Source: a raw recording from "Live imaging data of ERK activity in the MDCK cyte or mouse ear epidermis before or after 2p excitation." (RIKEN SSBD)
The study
The authors use 2paRAF, a RAF1 switch built on CRY2 fused to mTagBFP2, which absorbs two-photon light and passes the energy to CRY2. Light recruits RAF1 to the plasma membrane, upstream of ERK. ERK activity is read with a nuclear FRET sensor (EKAREV-nls, inferred) in MDCK cysts, mouse organoids and living mouse ear, with or without the phorbol ester TPA.

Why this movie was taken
It is the recording after stimulation in TPA-treated skin; baseline and untreated recordings are separate files. It shows the basal layer of the ear epidermis of a living mouse treated twice with TPA (dose and timing unknown). A strip was scanned at 810 nm less than 4 min before frame 1, so the stimulus itself is not filmed. Its position is inferred, not recorded: a horizontal band near the top, about rows 50-89 of 512. Left: sensor brightness (CFP + FRET). Right: same field, hue is FRET/CFP ratio (higher means more ERK activity), blue 0.66 or less, green 0.90, red 1.14 or more; saturated pixels grey. CFP and FRET channel identity is inferred. Hue in and around large bright round structures (probably hair follicles) is unreliable. One plane, 880 nm, 20 frames, 2 min apart, 0 to 38 min; each panel 339 µm wide. Spatially smoothed, fixed contrast, no registration, so tissue drift remains.

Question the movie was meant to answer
After a strip of TPA-treated epidermis is photoactivated, does ERK activity change inside or outside the strip, and if so when and where?

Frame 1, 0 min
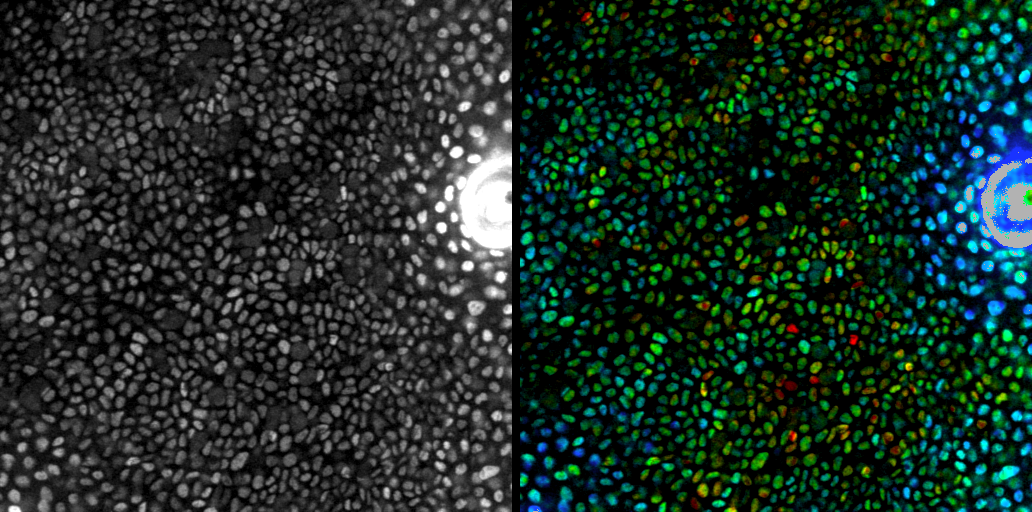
This is the basal layer of living mouse ear epidermis, a packed sheet of keratinocytes that divide to renew the skin and normally signal through RAF, MEK and ERK. In other work on mouse skin, ERK activity spreads between keratinocytes when an active cell sheds EGFR ligands that stimulate its neighbours; TPA, which activates PKC, probably primes this relay by promoting ligand release and proliferation. Here light makes CRY2 carry RAF1 to the plasma membrane in one strip, entering the cascade below the receptor. The test is whether ERK rises only in the lit cells, or also in neighbours that were never lit.

Minutes after the scan, ERK activity is mosaic: most nuclei read a low-to-intermediate EKAREV ratio, and a few isolated nuclei read high. These high cells are scattered, many of them far from the presumed strip, so they more likely reflect spontaneous or TPA-driven activity than the light. The strip does not stand out as a continuous active band, perhaps because the nuclear sensor lags RAF1 recruitment. Low ratios around the probable hair follicle cannot be trusted, since its glare contaminates them. Larger, dim, rounded cells among the compact nuclei may be cells preparing to divide, but one frame cannot show this.

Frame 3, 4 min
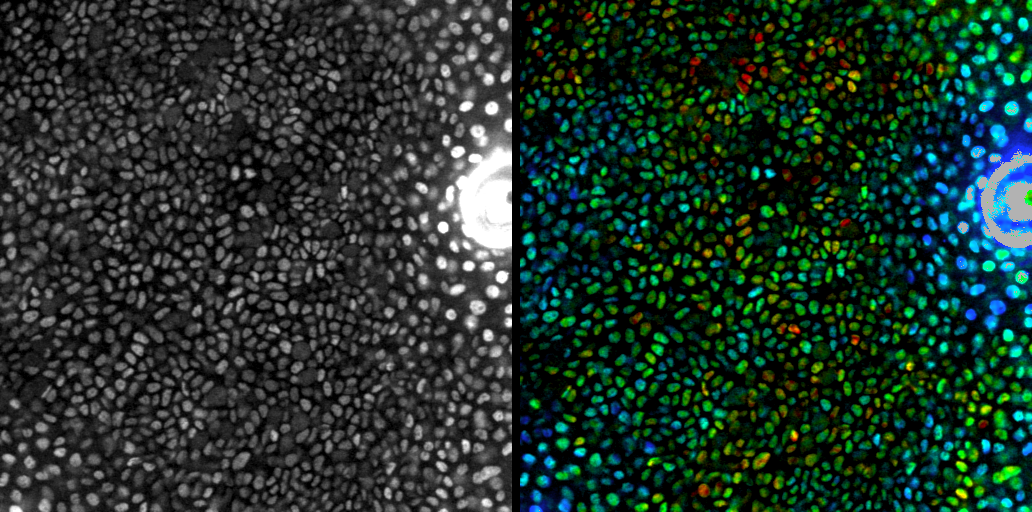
Keratinocytes in and around the presumed lit strip are now switching on ERK. At 0 min they barely stood out, at 2 min a few more read a raised EKAREV ratio, and by 4 min high and intermediate nuclei form a patchy band across much of the upper epidermis. This favours the lag suggested earlier: membrane RAF1 must activate MEK, then ERK, before active ERK acts on the nuclear sensor, which in other cells takes minutes. Direct activation is therefore the simplest reading.

The response is uneven, with very high clusters beside low nuclei, probably because cells differ in 2paRAF level or in negative feedback. Several isolated active cells far below the strip lost their high ratio meanwhile, as expected if spontaneous pulses were ending, though a focus shift could contribute. So the rise is not tissue-wide. A few high nuclei lie just below the band, but similar cells were scattered there before, so spread to unlit neighbours is not yet shown.

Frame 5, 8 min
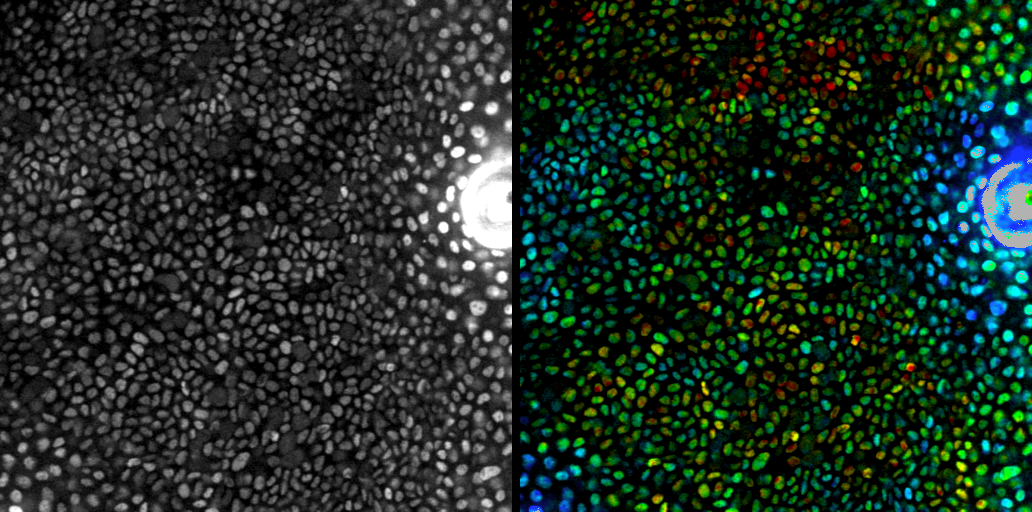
Keratinocytes in the lit strip are driving ERK harder, and more of them have joined. Between 4 and 8 min, the separate active clusters fill in to form a nearly continuous band of high-EKAREV nuclei, about 25 µm deep, that reaches toward both ends. This steady gain, with no new light since the scan, fits RAF1 still being at the membrane: in other systems, light-activated CRY2 takes minutes to relax in the dark. Sensor phosphorylation catching up with ERK could add to it.

The band's lower edge is sharp away from the follicle, where nuclei just below stay low. Below its middle and toward the follicle, the first rows of cells have begun to rise slightly, which could be the start of relay or light reaching past the strip.

A second, separate event is under way. About 200 µm below the strip, on the side away from the follicle, a patch of keratinocytes some 60 µm across has switched on together since 4 min, going from low to intermediate-high. Cells between it and the strip did not fire in sequence, and it rose at the same time as the lit cells. It is therefore probably a spontaneous or TPA-driven burst of the radial kind described in mouse skin (PMC4337632), not relay from the strip.

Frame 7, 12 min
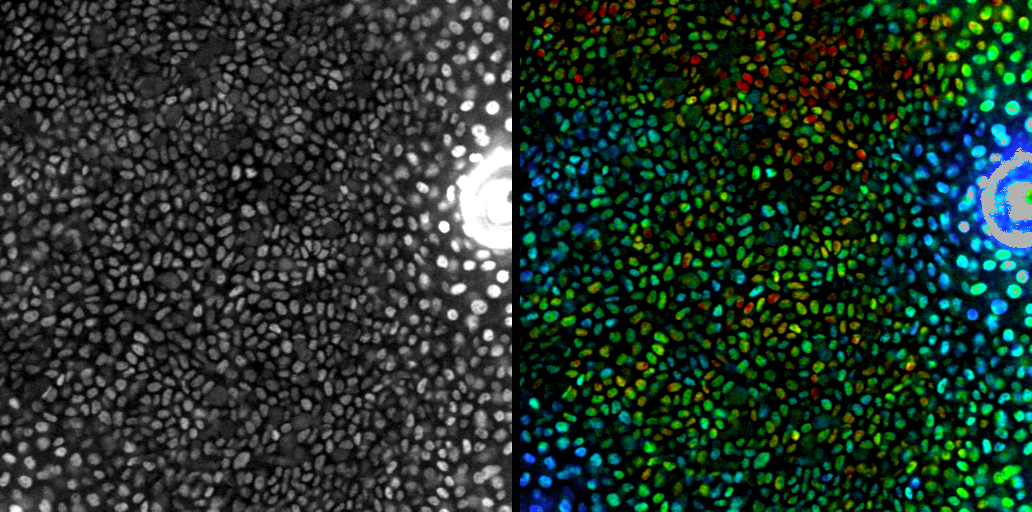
ERK activity now reaches keratinocytes just outside the presumed strip, the first clear hint of relay to unlit cells. Below its middle and toward the follicle, many low or intermediate nuclei at 8 min read intermediate to high by 12 min, up to several cell diameters away. Cells above the strip rise over the same minutes, so activity leaves it on both sides. Active strip cells may be shedding EGFR ligands, more readily after TPA; a delay of several minutes behind the lit cells suits release, receptor activation and sensor response. The front is ragged, so local TPA-driven pulses or light scattered past the strip remain possible.

Within the strip, the response has passed its peak: many nuclei stay high, but the group as a whole falls after 10 min, first at the end away from the follicle, perhaps as CRY2 relaxes or negative feedback acts. Nuclei just below that end stay low, so the downward spread is confined to the middle and follicle side.

The separate burst deep in the field is also changing. Its first cells are falling, while cells beside them on the side toward the follicle responded slightly later and remain raised. Cell-to-cell spread is therefore occurring in this TPA-treated skin away from the light too.

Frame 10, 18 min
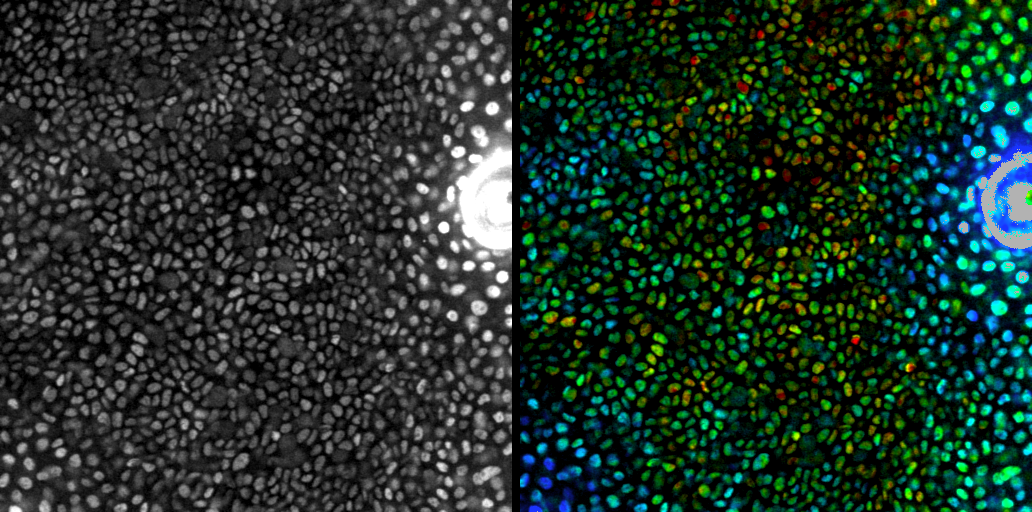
ERK activity is moving outward: lit-strip cells are quieting while unlit keratinocytes below them hold or gain activity. At 12 min the strip still held many high-EKAREV nuclei; through 14 and 16 min it thinned to intermediate nuclei with a few high ones, and the strip's end away from the follicle fell furthest. Meanwhile, high and intermediate nuclei filled in below the middle and toward the follicle. The rows closest to the strip were strongest up to 16 min, and by 18 min the highest ratios lie roughly 30 to 60 µm below its edge.

This strengthens the relay reading, since light scattered past the strip should have raised these cells along with the lit ones, not later. EGFR ligand shedding probably carries the signal, though no ligand is imaged. In the strip, CRY2 relaxation, negative feedback or both could end the response.

The downward spread stays lopsided: nuclei below the far end mostly stay low. Some cells above the strip also remain raised. The independent burst deep in the field has faded where it began, while small groups of cells nearer the middle still fire, as if it too is passing on and dying out. Such TPA-driven bursts still blur the interpretation of distant activity.

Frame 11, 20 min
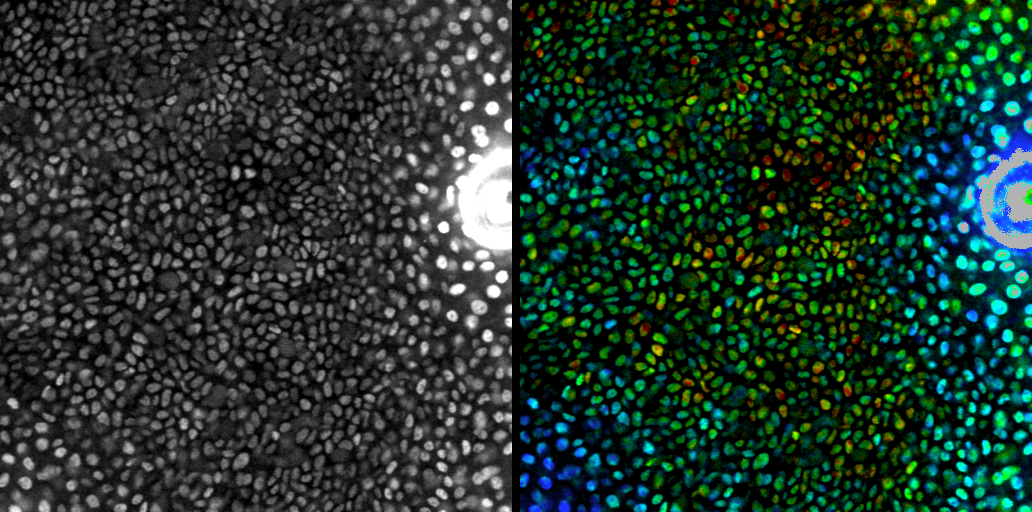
Unlit keratinocytes several cell diameters below the strip, toward the follicle, are strengthening their ERK response. Many nuclei there were already intermediate at 18 min; by 20 min more of them read a high EKAREV ratio and form a loose cluster, roughly 40 to 70 µm below the strip's edge. Over the same step, the rows of unlit cells nearest the strip drop back toward intermediate. The middle of the strip stays mixed, and its far end is low to intermediate. Near cells falling while farther cells rise is what a relayed pulse would produce, and is harder to explain by cells merely intensifying in place, although a single 2 min step is thin evidence.

The strip has not gone quiet everywhere: some nuclei near its follicle end still read high, so shutdown is uneven. Farther down, one isolated high nucleus falls to intermediate while others stay raised, consistent with separate TPA-driven pulses. Nuclei nearest the follicle remain low, but glare prevents taking this as a real barrier to spread.

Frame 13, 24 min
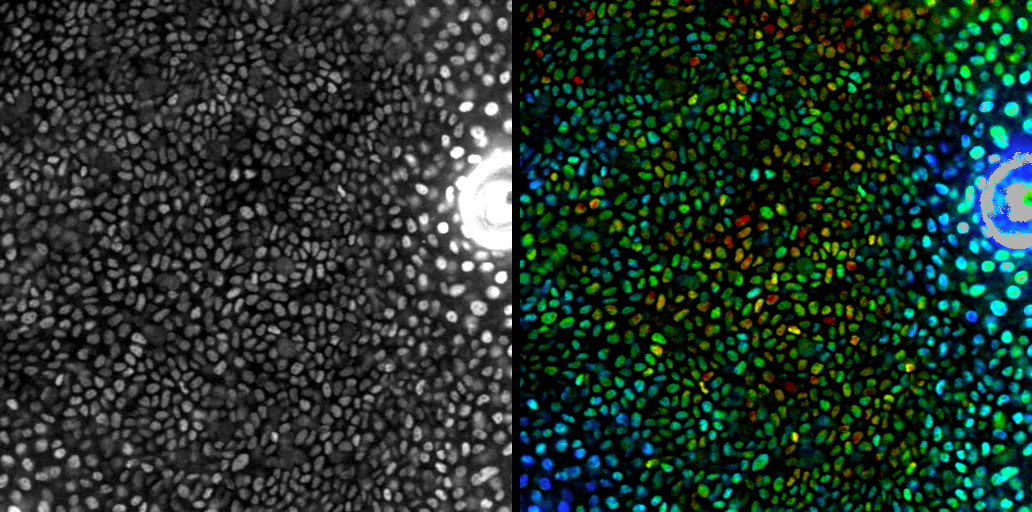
Unlit keratinocytes are now passing ERK activity farther from the strip. The loose cluster of high-EKAREV nuclei below the strip, toward the follicle, begins to thin at 22 min and is mostly intermediate by 24 min. Meanwhile, nuclei several rows deeper and nearer the middle of the field, already raised at 20 min, climb further, with a few very high. This continued handover favours a travelling pulse.

The nearer cells' decline is informative. If they were never lit, CRY2 relaxation cannot explain it, so ERK negative feedback, EGFR internalisation or ligand depletion probably ends each cell's response while the signal moves on. The front is still broad and ragged, because some nuclei behind it stay high.

A new group of keratinocytes has also fired since 20 min, on the side away from the follicle, close to the edge of the field and about 75 µm below the strip. Nuclei between it and the mid-field cluster are still low to intermediate, and the cells between it and the strip stay low. Nothing visible therefore connects it to either; it is probably a separate TPA-driven burst or activity entering from outside the field. Isolated high nuclei elsewhere show that single pulses also continue. Ratios nearest the follicle stay low but remain unreliable.

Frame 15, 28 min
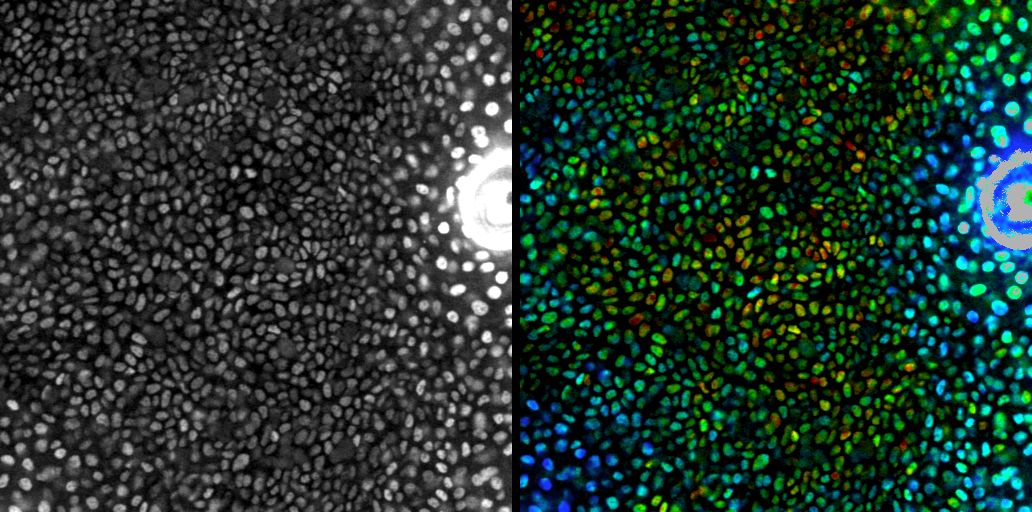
Unlit keratinocytes are carrying two fields of ERK activity at once. The mid-field cells well below the strip reach their strongest response around 26 min and are slightly weaker by 28 min. On the side away from the follicle, the group that fired near the field's edge by 24 min now fades where it started, while nuclei farther in, toward the follicle, climb to intermediate-high. This side activity therefore travels toward the mid-field cells, not outward from them, and the sideways spread cannot be credited to the strip's pulse. Its cell-by-cell advance, several µm per minute, still fits relay by shed EGFR ligand.

The mid-field zone is broad rather than a clean crest. Several very high nuclei fade, while a small group there strengthens between 26 and 28 min. Individual cells probably end their responses through feedback while ligand shedding keeps others active. The zone lies roughly 100 µm from the strip, so lingering RAF1 activation in lit cells cannot explain it directly.

A few nuclei in and just below the strip still read high, so TPA-driven pulses or renewed firing behind the spread remain possible. Cells in the lower far corner stay low, as do those nearest the follicle, where the ratio is unreliable.

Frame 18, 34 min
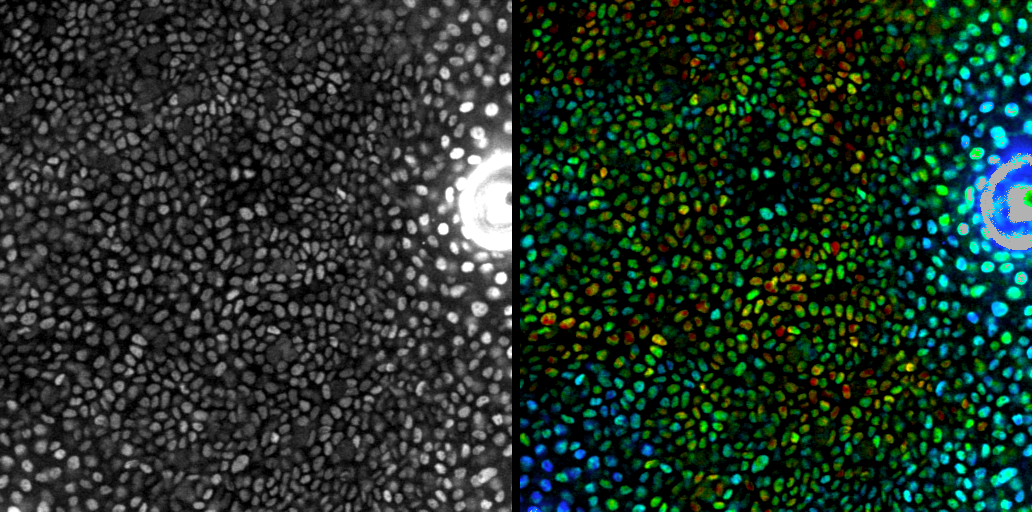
Keratinocytes in and just below the strip's follicle end are firing ERK again, more than 30 min after the light. A few raised nuclei there at 28 min become a cluster of high-EKAREV nuclei by 32 min, and it widens by 34 min. CRY2 has probably relaxed by now, so lingering RAF1 recruitment is a poor explanation. A similar burst arose within about 50 µm of this spot in the same skin before any photoactivation, and in other work such bursts recur at the same spots and often start near hair follicles (PMC4337632). A TPA-driven burst is therefore at least as likely as recovered cells answering ligand from the first pulse.

The largest deep change is on the side away from the follicle, about 150 to 175 µm below the strip, where a row of nuclei turns from low-intermediate at 28 min to intermediate-high and high by 34 min. The side activity seen at 28 min has meanwhile moved on toward the mid-field and is fading behind. The first mid-field zone is past its peak, though high nuclei remain around it, and more have appeared deeper toward the follicle, roughly 200 µm from the strip. So many patches firing together makes the strip's own contribution hard to trace. A less active zone separates the upper burst from the deeper ones. The lower far corner remains low.

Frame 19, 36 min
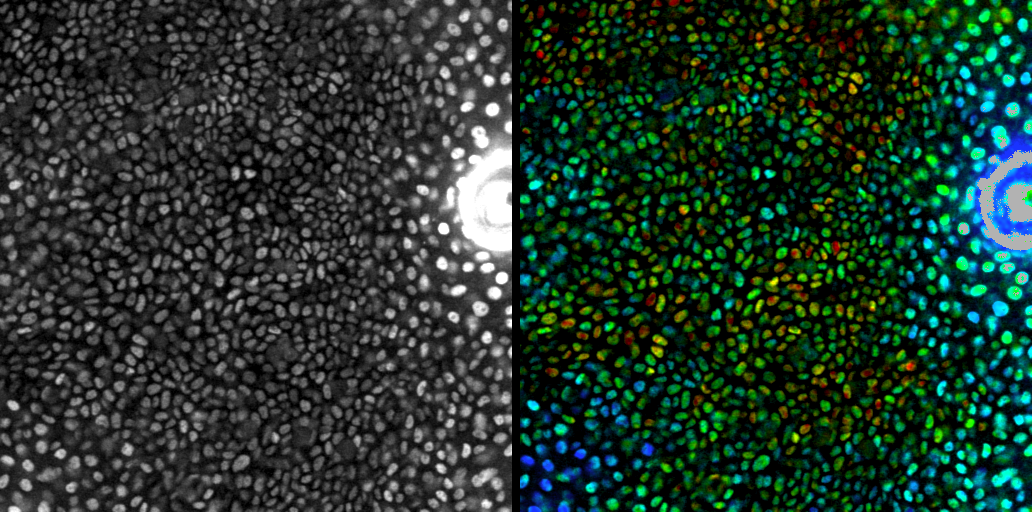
Keratinocytes at and below the strip's follicle end are sustaining the second ERK burst, and its weight is shifting slightly deeper. Several very high nuclei inside the strip fall back, while raised nuclei that were scattered below it at 34 min now join into a loose chain of high-EKAREV nuclei extending several cell diameters down and slightly toward the follicle. Most of these cells were already raised, with a few new neighbours added, so the step fits local relay by shed EGFR ligand but does not establish a second travelling wave.

The first mid-field zone is still declining, and the patch on the side away from the follicle is levelling off: several very high nuclei drop to intermediate-high while a few nearby rise. Cells deeper toward the follicle hold or gain a little. This is expected if feedback ends responses cell by cell while ligand keeps others active. The nuclei between the upper burst and the deeper zones stay mostly intermediate or low, perhaps still refractory from the first pulse. A TPA-driven burst independent of the light remains possible. The lower far corner stays low.

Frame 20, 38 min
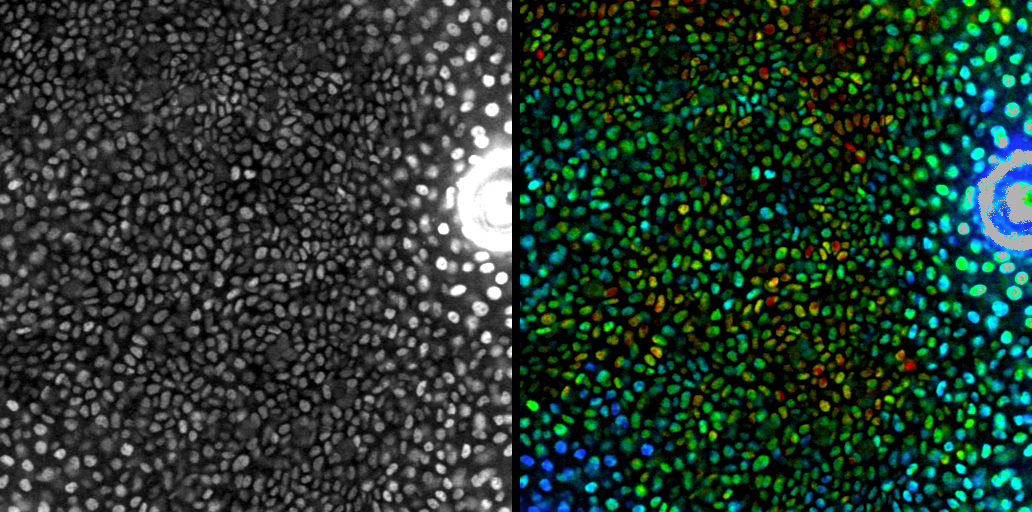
Keratinocytes in the second burst are consolidating their ERK response just below the strip's follicle end. Several intermediate nuclei between the high ones at 36 min rise, making a compact arc, while a few very high nuclei nearer the strip fall. That handover fits local relay by shed ligand, but the burst's deeper edge has not advanced, so a second travelling wave is still not shown.

The deeper activity is now waning most clearly on the side away from the follicle, where many high nuclei drop to intermediate; the first mid-field zone has returned to low-intermediate, leaving small high groups, probably as feedback outpaces fresh ligand. The lower far corner stays low.

Over 38 min, ERK rose first in the presumed lit cells, peaking by 8 to 10 min, then in cells beside them from 10 to 16 min and roughly 100 µm below by 24 to 26 min, as relay through TPA-primed tissue would predict. In the untreated skin, the lit strip responds but its neighbours do not, which supports a need for TPA. Separate bursts, deep in the field from 6 min and near the far edge from 22 min, show that TPA-driven firing contributes too, as it does before the light.

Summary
TPA-treated basal keratinocytes signal through RAF, MEK and ERK, and light carries 2paRAF to the membrane to drive that cascade in one strip. In other work, active keratinocytes stimulate neighbours by shedding EGFR ligands (PMC4337632). At 0 min ERK activity was mosaic, with isolated high cells far from the strip. Presumed lit cells switched on by 4 min and peaked at 8 to 10 min, matching a short lag through the cascade and sensor. From about 10 to 12 min, cells just outside responded, above the strip as well as below its middle and follicle side; by 18 to 20 min the strip had faded while unlit cells about 30 to 70 µm below it were high. By 24 to 26 min activity was mid-field, roughly 100 µm away, and the nearer cells had declined, probably through negative feedback. Separate bursts also arose: one about 200 µm below the strip from 6 min, and one near the field's far edge from 22 min that moved toward the follicle. From about 32 min, cells at the strip's follicle end fired again and deep far-side cells flared. By 38 min the deeper activity was weakening while the burst by the strip persisted.

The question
Yes: ERK rises inside the presumed strip first (4 to 10 min), then outside it (from about 10 to 12 min, clear by 16 to 20 min, mid-field by 24 to 26 min). Below the middle and follicle side of the strip, nuclei peak later the deeper they lie, down to about 120 µm beyond it, a trend absent from the TPA baseline and the untreated recording. In untreated skin the same kind of strip responds sharply while adjacent cells stay flat, which argues against light spilling over and for a role of TPA. The delayed, outward order favours relay. The cause of the distant activity is less secure. TPA baseline skin also shows local bursts, and its activity was already drifting up before the light. The apparent speed, about 8 µm/min, is several times the 1.5 µm/min, and the reach more than twice the roughly 50 µm, reported for spontaneous ERK spreads (PMC4337632), so independent bursts may have merged with the relayed pulse. There is one movie per condition, the strip position is inferred (though the active band matches it), no EGFR ligand is imaged, and ratios beside the follicle are unreliable.

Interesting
1. The strip's follicle end fires again from about 32 min. A similar burst appeared within about 50 µm of there in the same skin before photoactivation, so this may be a spot that fires repeatedly under TPA rather than recovery from a refractory state. The recurrence is clear, its cause is not. Longer recordings, unlit controls and an EGFR or ADAM17 inhibitor given after the first pulse would help.

2. Cells in the lower corner away from the follicle stay low even while the deep burst at 6 to 12 min fires right beside them, and they were equally low before the light. Their nuclei are brighter, rounder and more widely spaced, and a very bright structure sits at the field's corner. They may be another layer or state that does not relay, but depth or glare could bias the ratio. I am confident of the difference, not of its meaning. Z-stacks with keratin 14 and keratin 10 staining, plus direct activation there, would test it.

3. Some keratinocytes divide during the recording. In one mid-field cell, a compact bright nucleus at 4 min gives way by 6 to 8 min to a large, dim, rounded cell, as the sensor disperses when the nuclear envelope breaks down; the cell is cleft in two by 26 to 28 min, and compact nuclei re-form in the daughters by 36 to 38 min. Another dim cell resolves into paired nuclei by about 14 to 16 min. Confidence is high for the first cell. Other work links ERK spreads to G2/M progression (PMC4337632); a histone marker and longer imaging could show whether division here follows an ERK pulse.

